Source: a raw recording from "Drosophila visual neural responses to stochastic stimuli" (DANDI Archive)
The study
The authors image neurons of the motion-detection circuit in the optic lobe of living fruit flies by two-photon microscopy during visual stimulation. They alter ion channel expression in single cell types to ask how the timing of excitatory and inhibitory inputs sets the speed tuning of the direction-selective T4 and T5 cells.

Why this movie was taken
It is one of many recordings collected to measure the response dynamics of individual cell types, with and without manipulation. This is a control female with no manipulation listed; other flies in the set carry RNAi against the calcium channel cacophony in CT1. The single panel shows GCaMP6f fluorescence (brighter when calcium rises; 930 nm excitation) in lobula terminals of the inhibitory amacrine cell CT1. The clip is an excerpt of 780 of 10106 raw frames, 4 averaged per frame, about 0.31 s apart for about 60 s, assuming 13 Hz (the file also lists 3 Hz, taken as an error). Visual stimuli were used in the session, but their content and timing in this clip are not stored. Scale unknown. Contrast is fixed, with 1 px smoothing and no bleaching correction. Stored frames appear motion-corrected, so jumps and black margins may be artefacts; stripes or uniform flicker are probably stray stimulus light.

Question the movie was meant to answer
Does calcium in CT1 lobula terminals change over time during the session, and if so, where and how fast?

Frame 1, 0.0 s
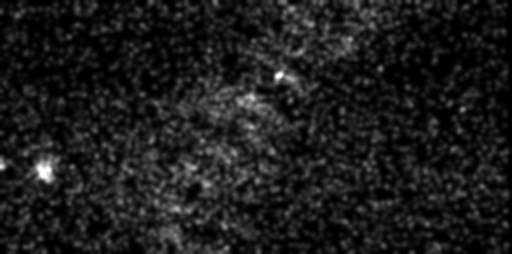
CT1 is a GABAergic amacrine cell with one terminal per column in the last medulla layer and in lobula layer 1, the modules joined by long neurites (PMC6338461). In other work its terminals respond as small compartments: an OFF bar raises calcium within about 5°, and an ON bar at the same place lowers it (PMC8371135). Each lobula terminal receives Tm9 synapses and fewer from Tm1 (PMC6338461), so a light decrement should raise its calcium. Voltage-gated channels such as cacophony can carry some of that calcium. The terminals inhibit T5 dendrites on the leading side of their receptive field, and the timing of this inhibition relative to excitation helps set T5's direction and speed preference. In this unmanipulated control, GCaMP6f tests when and where terminal calcium changes.

The terminal layer appears as a faint, patchy band crossing the field obliquely, barely above photon noise, so its calcium cannot yet be called low or high. A compact bright spot lies within the upper band, where it could be one calcium-loaded terminal or a noise event. A much brighter spot well away from the band could be a neurite with more indicator or autofluorescent material. A single frame cannot separate these or distinguish rest from activity.

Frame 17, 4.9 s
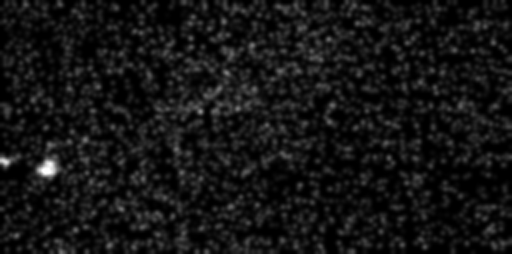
The CT1 terminals lose signal together at the end of this interval, as they would if calcium fell across many columns. GCaMP6f along the band is fairly steady for nearly three seconds, drops by about a third at 3.1 s, is back by 3.7 s, then falls from 4.3 s to about one third of its earlier level at 4.9 s. All groups along the layer take part. Less OFF drive from Tm1 and Tm9 to many columns could do this, and GCaMP6f is fast enough to report it, with signal decay rates of about 1–5 per second at 20 °C (PMC5138832). An axial shift that takes the thin terminal layer out of focus would also dim all columns at once.

The far bright spot keeps its brightness during the late fall, which excludes a drop in laser power then. It was dim at 3.1 s, so the first, brief dip is less secure. The compact spot in the upper band fades within 0.3 s and may be a noise event rather than a terminal's calcium. Stray stimulus light flickers strongly only in the first second and is steady during both dips, so it does not imitate them.

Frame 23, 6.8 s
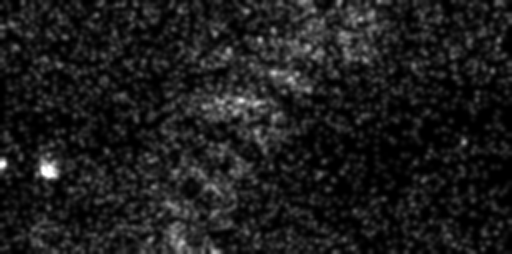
The CT1 terminals reach their lowest signal at 5.2 s and regain it over about 1.5 s, a smooth, layer-wide rise that would suit calcium refilling many terminals. GCaMP6f along the band roughly doubles between 5.2 and 5.8 s and quadruples by 6.8 s, with the upper, middle and lowest groups rising together. Renewed Tm1 and Tm9 drive could do this, as could the thin layer returning to focus.

The far bright spot jumps sideways at 5.2 s and drifts back. Darkened field edges show that motion correction shifted these frames, probably because the terminals it relies on had faded, so the jump is poor evidence that tissue moved. The band was already faint before the jump, and blur from misregistration would spread the layer's signal rather than remove it. The far spot's total signal does not fall either.

By 6.8 s the terminals appear as separate brighter clusters, strongest in the middle and at the lowest end. Such patchiness may mark where indicator or terminal membrane is dense, and need not mean that individual terminals are active independently. Stray light starts flickering again near 6.5 s, after the recovery has begun.

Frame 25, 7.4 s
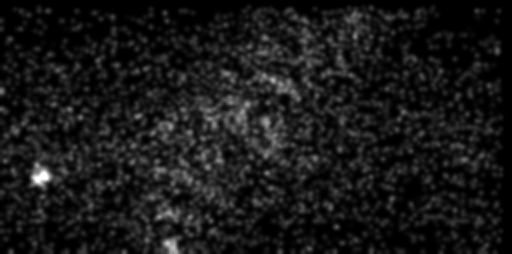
The CT1 terminals lose about a quarter of their signal within 0.6 s, returning to roughly the level they held before the earlier loss. GCaMP6f along the band peaks for a single frame at 6.8 s and is already falling at 7.1 s. Terminals could clear calcium this fast after a brief surge of Tm1 and Tm9 drive, but one high frame is close to photon noise.

The unevenness at 7.4 s is not good evidence for independent terminals. The upper band seems weakest, but stray stimulus light has dropped over that part of the field and a black margin cuts into it, while the middle and lowest groups keep most of their signal. The clusters change outline because few photons mark them in each frame.

The far bright spot is displaced by about the width of the new black margins, so motion correction produced most of that shift; it would also explain the loss of the spot at the field edge. The far spot's steady brightness again argues against a laser drop.

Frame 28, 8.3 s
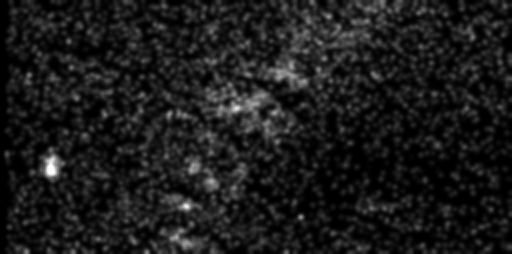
The CT1 terminals show no clear calcium change over these 0.9 s. GCaMP6f along the band wavers by about a fifth between frames, with the 8.3 s frame slightly higher, which is within the scatter of neighbouring frames. Fairly steady Tm1 and Tm9 drive would look like this, as would terminals near rest.

Several varicosity-sized spots in the lower band look sharper at 8.3 s, but a terminal holding more calcium should stay bright for more than one frame, and photon noise alone can sharpen such dim structures. Stray stimulus light is flickering strongly and is brighter over the upper than the lower field at 8.3 s, so contrast against the surround also varies.

After allowing for the registration shift, the upper streak and lowest spots keep their places relative to the far bright spot. The clusters are therefore fixed columnar terminals that stay in the imaged slice, which argues against a large focal change here.

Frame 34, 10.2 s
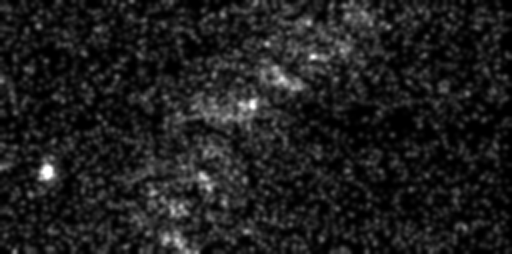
The CT1 terminals begin to gain signal together toward the end of this interval, the start of a layer-wide rise that fits calcium entering many columns. GCaMP6f along the band is level to about 9.5 s, apart from one low frame at 8.6 s, then climbs by about a fifth to 10.2 s. The upper, middle and lower groups all reach higher values, the lowest terminals most clearly. Tm1 and Tm9 driving many terminals at once could produce this, even though each terminal is semi-isolated, if the stimulus covers much of the visual field.

The far bright spot does not brighten, so higher laser power is not the cause. Background light is slightly raised but is also present outside the layer, and the terminals rise above it.

A compact spot at the upper end of the middle group stands out at 9.8–10.2 s. It marks one of the brightest fixed terminals and need not be active alone, because its neighbours gain signal too. Steadier tissue or focus could sharpen these structures, so the rise is not yet proof of calcium.

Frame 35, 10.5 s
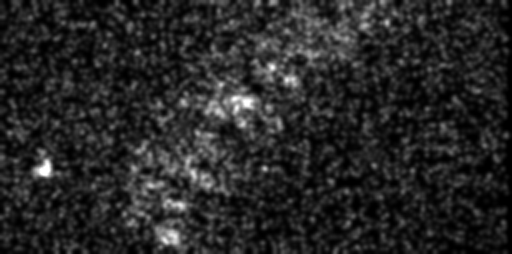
The CT1 terminals gain signal across the whole layer, the continuation of a rise that began about one second earlier. GCaMP6f along the band, after subtracting the background, is now about half again above its 8–9.5 s level. The lowest, lower and middle groups have all strengthened; the upper streak has levelled off while the band beyond it rises. Calcium entry into many terminals at once, driven by Tm1 and Tm9, fits this better than activity starting in one column and spreading to its neighbours.

Background is also raised over the entire field in this frame, probably by stray stimulus light, and this exaggerates how bright the band looks. The increase in the terminals is larger than the increase outside them, however. The far bright spot does not brighten, which argues against a laser increase.

The middle group's extra patches and the broken upper streak are changes of outline in dim structures, where photon noise and small residual shifts can rearrange the detail without any change in which terminals are active. A better-focused layer remains the main alternative to calcium.

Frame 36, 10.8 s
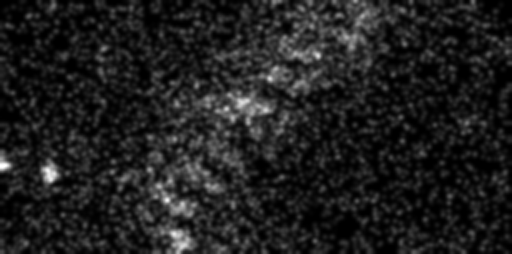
The CT1 terminals keep their layer-wide high signal, so the rise outlasts the flash of background light that accompanied it. GCaMP6f along the band falls by only a few per cent in this 0.3 s, while the background drops by about a third, back to its usual level. Stray light therefore did not create the increase. The middle group is slightly lower and the lower terminals are as bright or brighter, a difference too small to show that individual terminals follow separate inputs. Calcium still held high by Tm1 and Tm9 drive, or clearing slowly after it, would explain this.

The compact varicosity at the upper end of the middle group looks more diffuse, but the tissue image has shifted between frames, and averaging during a shift blurs small structures without changing how much signal the layer contains. A bright spot returns at the field edge as the opposite black margin disappears, so it is a result of registration, not a newly active terminal.

The far bright spot is no brighter, which again separates the terminals' gain from laser power. A focal change is still possible.

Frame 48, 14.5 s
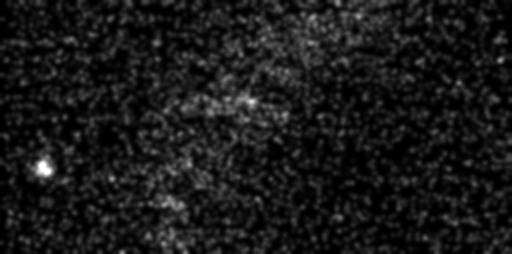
The CT1 terminals come down from their shared peak in two stages, as expected if calcium clears after a burst of drive and then drive falls again. GCaMP6f along the layer drops by about a quarter by 12.0 s, roughly a second after the peak, and then holds a level still above that of the first eight seconds. Stray stimulus light flickers strongly until about 12 s and is steadier afterwards, so the first decline accompanies a change in the stimulus, although what the fly was shown is unknown.

Between 14.2 and 14.5 s the signal weakens by another quarter in every group along the layer. The far bright spot keeps its brightness, which excludes a laser drop. Less Tm1 and Tm9 drive to many columns could do this; a small focal shift of the thin layer could too.

A short curved patch between the middle and lower groups is distinct at 11.4 s and largely gone by 12.0 s. One semi-isolated terminal could produce it, but a single frame at this photon level is no more than a candidate. The compact spot at the middle group's upper end recurs at 12.6, 13.8 and 14.5 s because it is a fixed, indicator-rich terminal.

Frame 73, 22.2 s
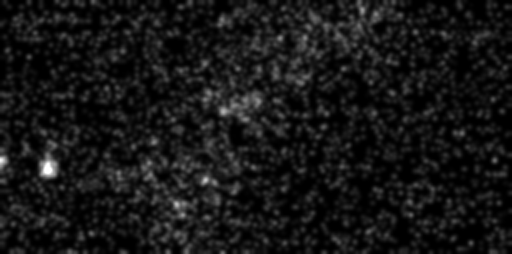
The CT1 terminals lose and regain signal together, first within about a second and again at the end. GCaMP6f along the whole layer falls to about half its usual level at 14.8 s, is restored by 16.0 s, dips again by a third at 16.3–16.6 s and recovers by 17.2 s. It then stays level until about 21.5 s and weakens to 22.2 s. Tm1 and Tm9 drive that stops and returns over many columns could produce this, with GCaMP6f fast enough to follow.

The layer acts largely as one unit. At 14.8 s the lowest, middle and upper groups all fade in the same frame, and a thin arc at the edge of the middle group remains visible. Small differences between groups later in the interval, such as a clearer upper streak at 20.9 s, are within photon noise.

The far bright spot keeps its brightness and hardly shifts at 14.8 s, so neither laser power nor sideways movement explains that loss; a purely axial shift still could. Stray light is steady at 14.8 s, begins to flicker near 16.6 s and is steadier again by 22 s.

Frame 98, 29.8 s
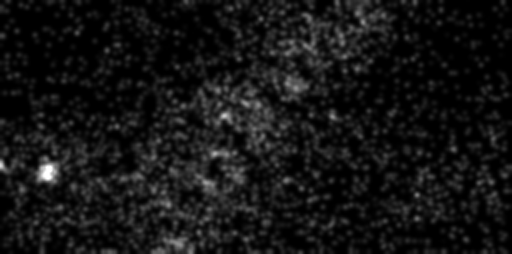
The CT1 terminals go through another shared loss and recover in about a second. GCaMP6f along the layer dips at 22.5 s, partly returns at 22.8–23.1 s, then falls to less than half its usual level at 24.0 s and is restored by 24.9 s. A shorter dip by about a third at 26.8 s also recovers within 0.6 s. Calcium falling and refilling in many terminals as Tm1 and Tm9 drive pauses would have these time courses. The signal then holds a modest level to 29.8 s.

At 24.3 s the far bright spot is displaced by about the width of a black margin at the field edge, so motion correction moved that frame and the jump is not evidence of tissue movement. Its total signal changes far less than the terminals' does. Axial defocus cannot be excluded.

Stray stimulus light is steady during the 22.5 and 24.0 s losses and flickers strongly from about 27 s, while the terminals stay up. Stimulus and signal may therefore be linked. Raised or lowered background at 27.4–29.8 s alters the band's apparent contrast but not its underlying level. Small bright varicosities in single frames, as at 28.6 s, are not separable from noise.

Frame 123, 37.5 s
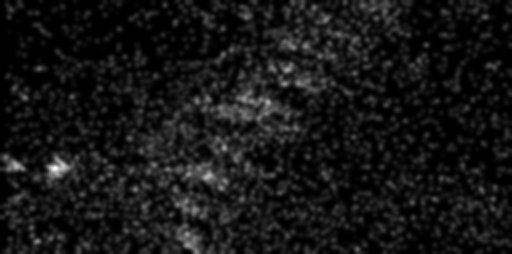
The CT1 terminals lose and regain signal together at least twice, good evidence for a shared, repeated change. GCaMP6f along the layer falls by about two fifths in under a second to 32.3 s and is back by 32.9 s. It falls again by half between 34.5 and 35.1 s, stays low except for a partial return at 35.7 s, and climbs steadily from 36.0 s to 37.5 s. Intermittent OFF drive from Tm1 and Tm9 to many columns could produce both the fast falls and the slower second recovery.

The terminals lose most, while a thin arc along the middle group persists. The far bright spot keeps its brightness and is displaced at 35.1 s by about the width of a black margin, so motion correction moved that frame. Sideways movement therefore does not explain the loss, although axial defocus remains possible.

Background is ordinary at 32.3 and 35.1 s and unusually dark in some frames, such as 31.1 s. Stray light flickers until about 32 s, is steady through the losses, and flickers again from about 37 s, as the terminals recover. This would fit a link to stimulus epochs, but the light shown is not recorded.

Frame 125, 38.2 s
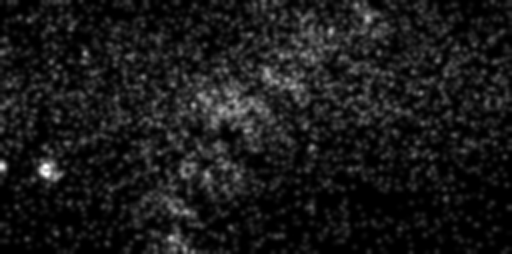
The CT1 terminals complete their recovery and hold it, with a gain of only about a tenth over these 0.7 s. If this is calcium, Tm1 and Tm9 drive is now roughly balancing clearance. The GCaMP6f signal in the middle group tightens at 37.8 s, then spreads into a softer patch by 38.2 s. The cluster below it breaks into small spots and then a diffuse patch, while the lowest terminals persist. Photon noise and small shifts explain this reshaping better than calcium spreading between terminals, which are nearly isolated electrically.

Background rises at 38.2 s over the upper part of the field and is dark over the lower, as stray light changing during the scan would produce. The stimulus light is thus changing quickly while the terminals stay at their restored level. Because calcium and GCaMP6f lag any light change, these few frames cannot show whether the terminals follow the individual flickers.

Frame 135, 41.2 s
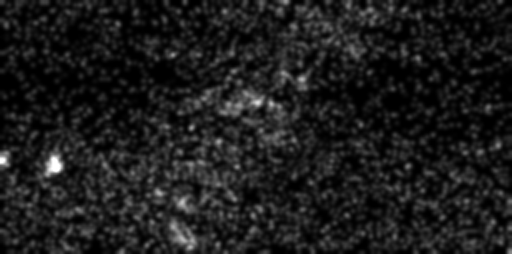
The CT1 terminals keep a modest signal for another three seconds without the shared loss seen at 32.3 and 35.1 s. GCaMP6f in the middle group stays recognisable throughout, which would fit calcium held near one level by continuing Tm1 and Tm9 drive, or simply dense indicator there. The losses therefore did not recur at a regular interval of about 3 s, although irregular drive remains possible.

A compact varicosity near the middle group's upper end is distinct from 38.8 to 39.7 s, merges into a diffuse patch at 40.3 s, and gives way to a sharp streak at 40.6 s. The lowest terminals sharpen in that same step, as the far bright spot goes from faint and broad to bright and compact. This shared change favours steadier tissue or focus over calcium entry. The cluster between them does not follow: its small spot at 40.6 s is gone by 41.2 s, too briefly to separate one terminal's calcium from noise.

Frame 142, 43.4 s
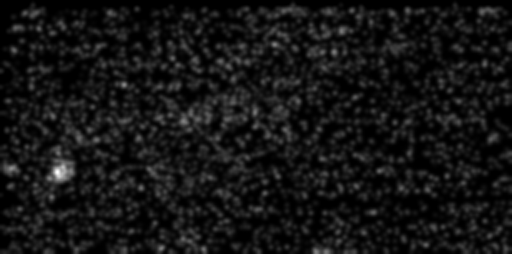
The CT1 terminals lose about two thirds of their signal in roughly a second, another shared loss like those seen earlier. GCaMP6f along the layer begins to weaken by 42.5 s, falls through 42.8 and 43.1 s, and is a faint haze at 43.4 s. All groups decline together, and only a weak middle patch remains. Falling Tm1 and Tm9 drive could lower calcium in many columns at this pace; GCaMP6f signal decays at about 1–5 per second at 20 °C (PMC5138832), so the speed does not exclude calcium.

The far bright spot shifts during the loss but keeps most of its total brightness. Darkened field edges show that motion correction displaced these frames, probably after losing the terminals as its reference. Sideways shift and blur would spread the layer's signal, not remove it. An axial movement away from the terminals remains possible.

Stray light flickers strongly until about 41.8 s and is steady as the terminals fade, so this loss, too, comes when the flicker stops. Pinpoint flashes at 42.8 s, one in the upper band and one outside it, last a single frame and are probably detector noise.

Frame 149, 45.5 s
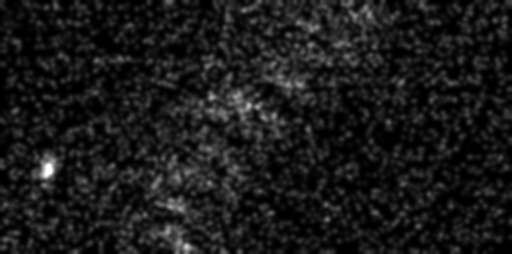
The CT1 terminals stay at their low for about 0.6 s and then regain most of their signal in about 0.6 s, together along the whole layer. GCaMP6f is flat and faint from 43.4 to 44.0 s, doubles by 44.3 s, is nearly restored by 44.6 s and holds to 45.5 s. Renewed Tm1 and Tm9 drive to many columns could raise calcium this quickly.

Thin processes along the inner edge of the layer, probably CT1's connecting neurites, can still be traced faintly at 44.0 s while the columnar terminals have gone. A loss confined to the terminals suits calcium, because gross defocus should erase thin neurites as well. A small axial shift toward the neurites could still mimic it.

The far bright spot returns to its place as the black margin closes, which shows motion correction recovering its reference rather than tissue settling. Its total brightness is similar in the low frames and after recovery. Stray light remains steady throughout, so the terminals recover before the next flicker begins, and the onset of flicker cannot be what restored them.

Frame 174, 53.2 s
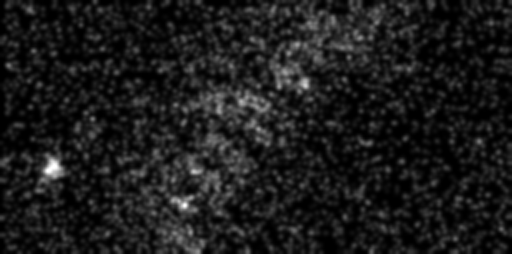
The CT1 terminals strengthen slowly through this interval and show no further shared loss. GCaMP6f along the layer rises by roughly a quarter, from its 45.5–46.5 s level to values between 23 and 31 raw units, with the highest frame at 51.7 s, and is still raised at 53.2 s. Upper, middle and lower groups all contribute. Stronger or more continuous Tm1 and Tm9 drive could hold calcium higher, and stray light flickers strongly from about 47 to 52 s, so a stimulus was probably being shown. A gradual improvement in focus would look similar.

The middle group changes outline most visibly, as an arc at 49.2 s, a haze at 50.8 s and a bright patch at 52.0 s, but it varies no more than the other groups in signal. Higher background at 50.8 s, probably stray light, reduces its contrast.

At 53.2 s a lower varicosity stands out. It sits on a fixed columnar terminal that is bright in many frames, so it need not be a separate event. The pinpoint in the middle group at 46.8 s has no clear match at 48.0 s and is probably noise.

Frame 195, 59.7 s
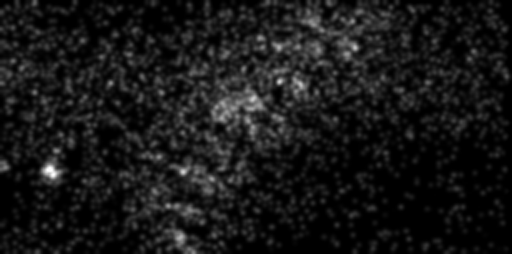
The CT1 terminals keep their raised signal for two seconds, go through one more shared but partial dip, and recover by the end. GCaMP6f along the layer is level to 55.1 s, falls by about two fifths to 56.0 s, rebounds at 56.3 s, dips again at 56.6 s, and regains its usual level by 57.2–58.5 s. A lull in Tm1 and Tm9 drive could do this, as could a depth shift. The far bright spot is at full brightness at 56.0 s, which excludes a laser drop then, but it is a third dimmer at 56.6 s, so the second dip may be partly a movement.

The lower varicosity remains visible at its fixed site, weaker in the dip and bright again at 57.5 s. It is a real terminal, but its extra fluctuations do not outlast single frames and cannot be told from photon noise.

Stray light is steady through the dip and flickers again from about 57.5 s. At 59.7 s background is raised above and dark below, which exaggerates the lowest terminals' contrast. Over the minute the layer has risen and fallen mostly as a unit, without a lasting trend, and its dips fell mainly while the stimulus light was steady.

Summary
CT1 is a GABAergic amacrine cell with one terminal per column of lobula layer 1. Tm9 and, with fewer synapses, Tm1 contact these terminals (PMC6338461); light decrements raise their calcium within about 5° and increments at the same place lower it (PMC8371135). The terminals inhibit T5 dendrites. In this movie GCaMP6f marks a curved row of dim columnar terminals, with thin processes along its inner edge that are probably connecting neurites. All keep their places.

The layer rises and falls as a unit. It drops to a third or less at 4.9–5.2 s and recovers by 6.5 s, then climbs from about 9.5 s to its highest level at 10.5 s, half again above the preceding level, and declines by 12 s. Further shared losses come at 14.8, 16.6, 22.5–24.0, 26.8, 32.3, 35.1–36.3, 43.4–44.0 and 56.0–56.6 s. Between them the signal is modest, slightly stronger at 47–55 s. No travelling wave or lasting trend appears.

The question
Yes for the signal, and probably for calcium. GCaMP6f signal changes across the whole visible layer: one shared component carries about four fifths of the variance of six groups of terminals. Full losses and recoveries take about 0.6–1.5 s (42.5–43.4 s, 44.0–44.6 s, 5.2–6.8 s), within reach of GCaMP6f (PMC5138832).

Calcium is favoured because the losses are specific. In the deepest dips the terminals keep about 28% of their usual signal, while the thin processes beside them keep most of theirs and the far spot keeps its brightness. Laser drops are excluded, and sideways jumps of the far spot largely match the black margins, so motion correction produced them. Stray light does not explain dips in which background is unchanged. A small axial shift that swaps terminals for neurites is not excluded. Local events, such as that at 11.4 s, are not separable from noise, and the assumed 13 Hz rate limits every stated speed.

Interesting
1. Stray light alternates between strong flicker and steadiness about every 10.2 s, and three other control flies show the same cycle, so it probably reveals stimulus epochs. Of the 30 dimmest frames here, 28 fall in steady epochs. Terminal calcium may be sustained by the stimulus and lapse without it. With six cycles, random time shifts match this about one time in nine, so confidence is low to moderate. The steady-epoch dips come at varying delays, and recovery at 44.3 s precedes the next flicker. A stimulus log and a longer excerpt would decide.

2. Terminals lose signal while the presumed neurites hold theirs. That would suit calcium entry confined to the terminals, consistent with compartments, yet all terminals change together, as a wide-field drive or a brain-state signal would make them. Confidence is moderate. A red structural marker and volume imaging would separate this from an axial shift; small OFF spots should then drive single terminals.

3. The dips are unusually deep. Four other control flies fall to about 83–96% of their median in their dimmest twentieth of frames, against about 53% here. This recording is much dimmer, and the others contain more bright material, so the comparison is rough. The far spot does not follow the terminals and is probably autofluorescent or an indicator-rich process (moderate confidence).

